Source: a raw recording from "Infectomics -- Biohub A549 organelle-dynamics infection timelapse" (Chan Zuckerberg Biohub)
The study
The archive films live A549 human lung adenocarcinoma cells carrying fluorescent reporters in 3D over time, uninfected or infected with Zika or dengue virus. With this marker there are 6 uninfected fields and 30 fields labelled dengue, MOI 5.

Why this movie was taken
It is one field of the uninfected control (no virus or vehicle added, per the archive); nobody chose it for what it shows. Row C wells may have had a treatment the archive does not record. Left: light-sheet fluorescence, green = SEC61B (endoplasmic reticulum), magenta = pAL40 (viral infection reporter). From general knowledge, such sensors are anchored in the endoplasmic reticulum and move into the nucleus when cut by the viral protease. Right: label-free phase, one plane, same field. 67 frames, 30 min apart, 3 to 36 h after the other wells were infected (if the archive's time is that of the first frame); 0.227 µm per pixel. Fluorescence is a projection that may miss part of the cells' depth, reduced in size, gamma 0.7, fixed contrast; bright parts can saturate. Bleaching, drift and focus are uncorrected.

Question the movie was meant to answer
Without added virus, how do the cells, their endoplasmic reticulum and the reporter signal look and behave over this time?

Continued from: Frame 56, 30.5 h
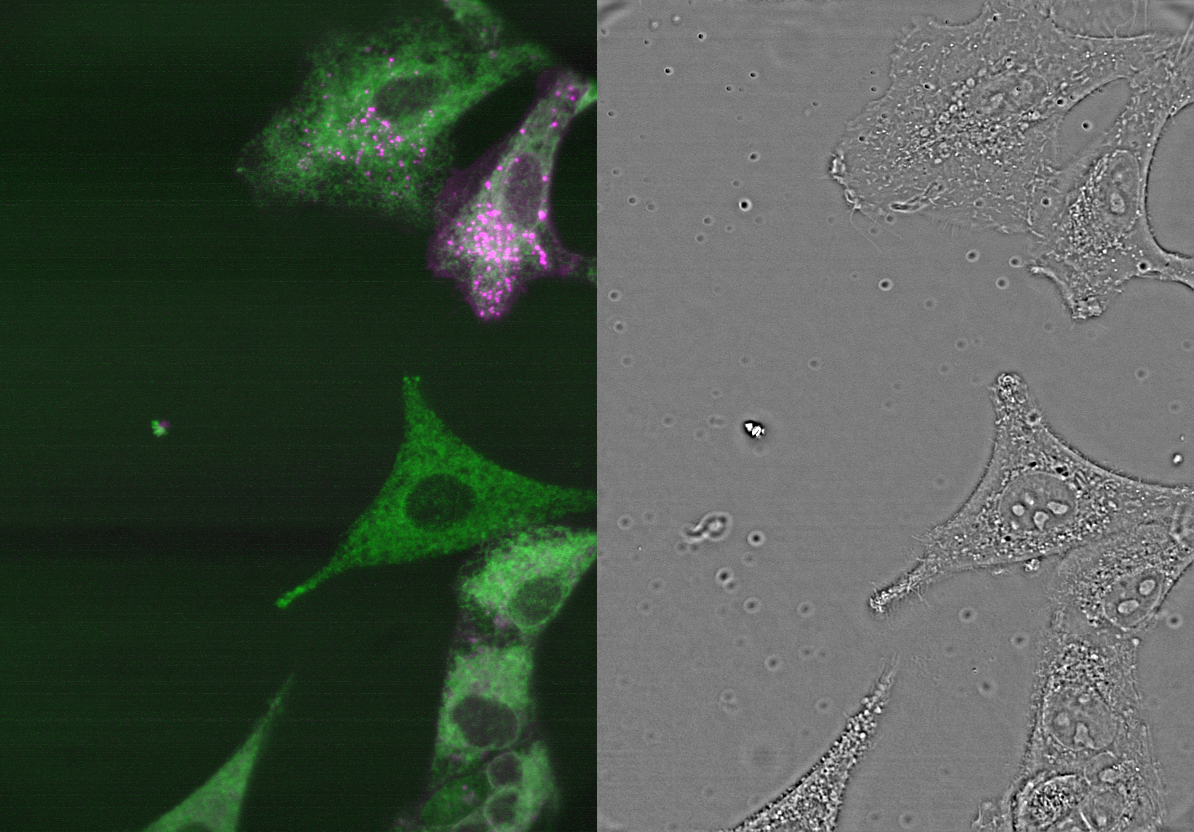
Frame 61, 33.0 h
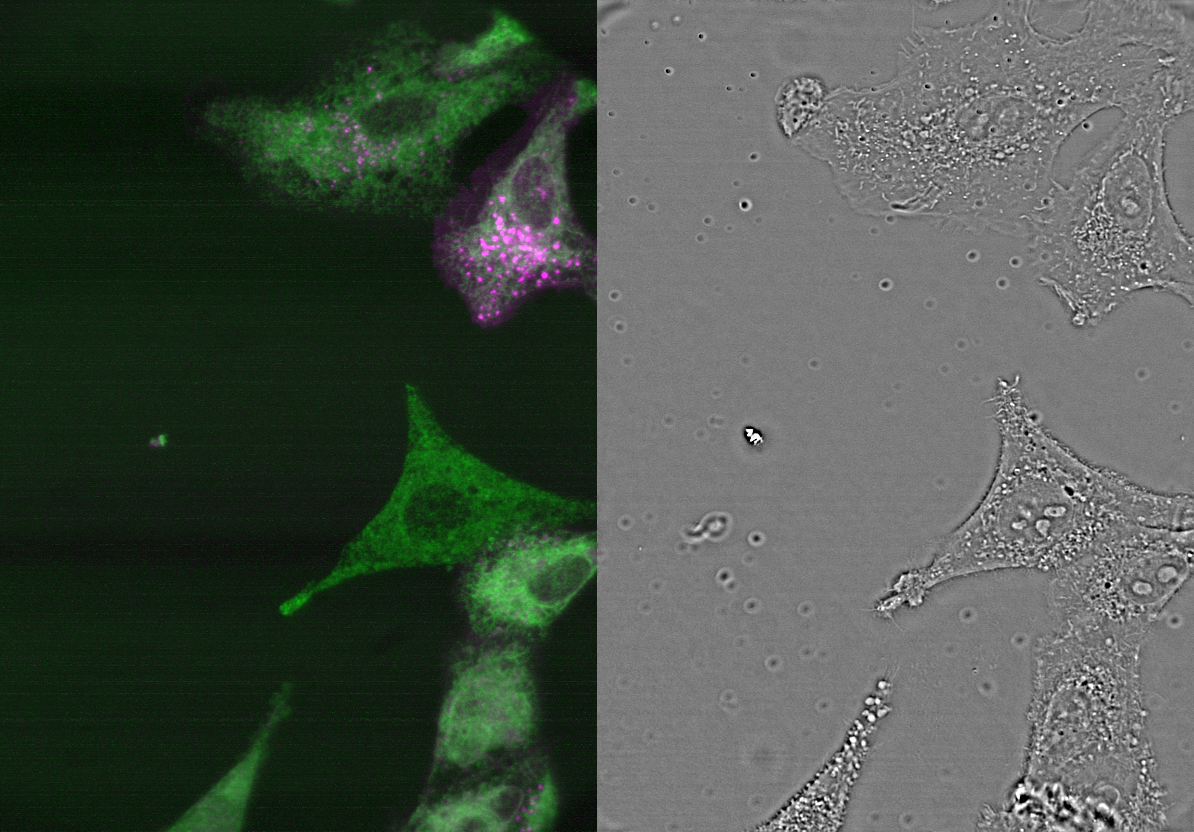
The newcomer pauses again, then launches another protrusion toward open ground. Its margin stays smooth from 31.5 to 32.5 h; within the next 30 minutes a neck pushes out, capped by a rounded ruffle with faint pAL40 and almost no SEC61B. ER fills the neck behind it, again fitting actin leading and ER following.

The compact, granular SEC61B-positive cell at the lower edge, the old partner of the pAL40-positive mother, probably dies. Its rounded body is intact at 31.5 h but is replaced by a blebbed, highly refractile mass by 32.0 h, when its SEC61B is only a remnant; by 32.5 h that signal is gone, though some of the body may simply have lifted out of the imaged depth. The small envelope rings do not belong to it. They lie in a pAL40-positive neighbour, at least one is still closed at 33.0 h, and that neighbour's ER spreads into the vacated place, which argues against a fragmenting nucleus. The daughter beside it loses its clear nuclear oval in SEC61B while phase still shows its nucleus, so ER probably now overlies it.

The SEC61B-only sister pulls in its upper ruffled end by 31.0 h, leaving a spike, and ruffles near its lower tip by 32.5 h. The very bright cell's puncta spread sideways; its nucleus stays dimmer than its cytoplasm, so cleavage remains unsupported.

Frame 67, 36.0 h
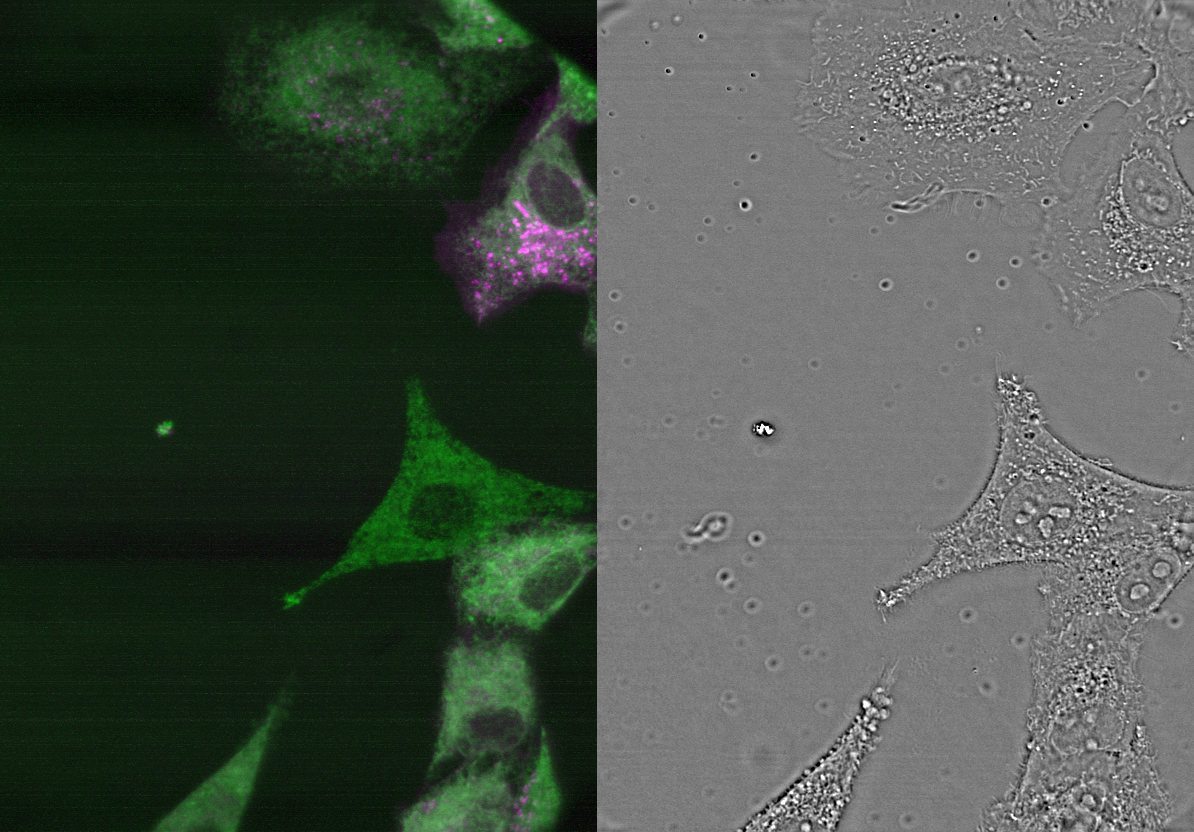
The newcomer ends the movie well flattened. Its neck loses its ruffle by 33.5 h, leaving fine retraction fibres at the tip. A second ruffle with a faint pAL40 rim rises from its upper corner at 34.0 h and is gone by 34.5 h. Its margin then spreads evenly, while SEC61B dims to a sparse lace and granules gather around the nucleus, as expected if organelles stay central in a thinning cell. Such ruffles last less than an hour, so most of these attempts to move do not become lasting fronts.

The refractile remains of the dead cell at the lower edge shrink but linger until about 35.0 h, then leave only flat, adherent cells in view. The pAL40-positive neighbour now covers that place with a continuous ER, so the death stayed confined to one cell. The nearby daughter's nucleus reappears in SEC61B, so ER no longer masks it.

Some of the very bright cell's pAL40 puncta become streaks beside the nucleus from 34.0 h, perhaps tubular or aligned vesicles. Its nucleus rounds up yet stays dimmer than its cytoplasm. No visible nucleus has shown clear sensor entry through 36 h, despite migration, division and ER remodelling.

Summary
In these A549 cells, ruffled edges, presumably actin-driven, usually advance first and the ER, marked by SEC61B, follows, probably along microtubules. From 3 to 12 h, the cells repeatedly switch direction, leaving retraction fibres as they withdraw. The dense neighbour squeezes between two cells and leaves by 10.5 h, and both spread into its space.

Three cells probably divide, each passing from flat to respreading daughters within an hour. The lower left cell rounds at 8.0 h, and afterwards one nucleus lies in this field and one in the adjoining field where there had been one. The upper SEC61B-only cell rounds at 14.0 h and is two cells by 14.5 h. The pAL40-positive cell below rounds by 18.5 h and is two cells by 19.0 h. No split is caught. In the two cells seen whole, ER is excluded from the centre, then closes around the new nuclei by 15.0 and 20.0 h.

From 21.5 h, pAL40-positive cells migrate in. The newcomer alternates short-lived ruffles with pauses and ends broad and thin at 36 h, its ER a sparse lace. A compact cell that blebbed at 10.0 h probably dies at 32.0 h.

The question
The movie answers the question partly. Without added virus, most cells stay adherent and motile, and several divide. The ER changes with cell shape, from compact (7.5 h) to lacy (36 h), and rebuilds nuclear envelopes after rounding (14.0 to 20.0 h). pAL40 expression is uneven, and in the well-resolved nuclei pAL40 is about 0.2 to 0.5 of the nearby bright cytoplasm, with no rise after mitosis. In a field labelled dengue from row D of the plate, by contrast, most nuclei are several times brighter than their cytoplasm by 12.5 h. Cleavage therefore has no support here, and the faint nuclear haze could be overlying cytoplasm or a little nuclear sensor.

This is one sparse field with few pAL40-positive cells. An unrecorded treatment of row C remains possible, so the row D field is an imperfect reference, and bleaching limits any reading of brightness.

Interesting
1. pAL40 extends beyond SEC61B at cell edges, most clearly in the very bright cell at 27 and 36 h. Some sensor may reach the plasma membrane or cytosol, perhaps through overexpression. One published dengue sensor is anchored by the transferrin receptor's membrane segment (PMC9640912); whether pAL40 is built that way is unknown, but leak to the surface and endosomes would fit both rims and puncta. I am fairly sure of the mismatch, less of its cause, since weak SEC61B in thin edges could contribute. A plasma-membrane marker, a second ER marker and graded expression would test it.

2. Daughters reoccupy their mother's footprint. The lower left daughter returns to nearly the same point at 8.5 h, and the SEC61B-only daughter's upper arm points along its mother's fibres and ends near her former arm tip (7.5, 14, 27, 36 h). Retraction fibres are a known memory of interphase shape (PMC7614879); what is notable is that the arm is still there 22 h after division. My confidence is moderate from two cases; cutting fibres by laser during mitosis would test it.

3. Refractile granules crowd the lower left daughter's process at 27 and 36 h, while its pAL40 puncta are much less evident than in the mother at 3 h. Neighbouring fields of this well also become granular, and some of their cells collapse by 36 h, so long imaging or an unrecorded treatment may stress the cells. Lipid droplets or lysosomes plus sensor turnover are possible, as are bleaching and focus. My confidence is low; BODIPY and LysoTracker staining with reduced-light controls would help.

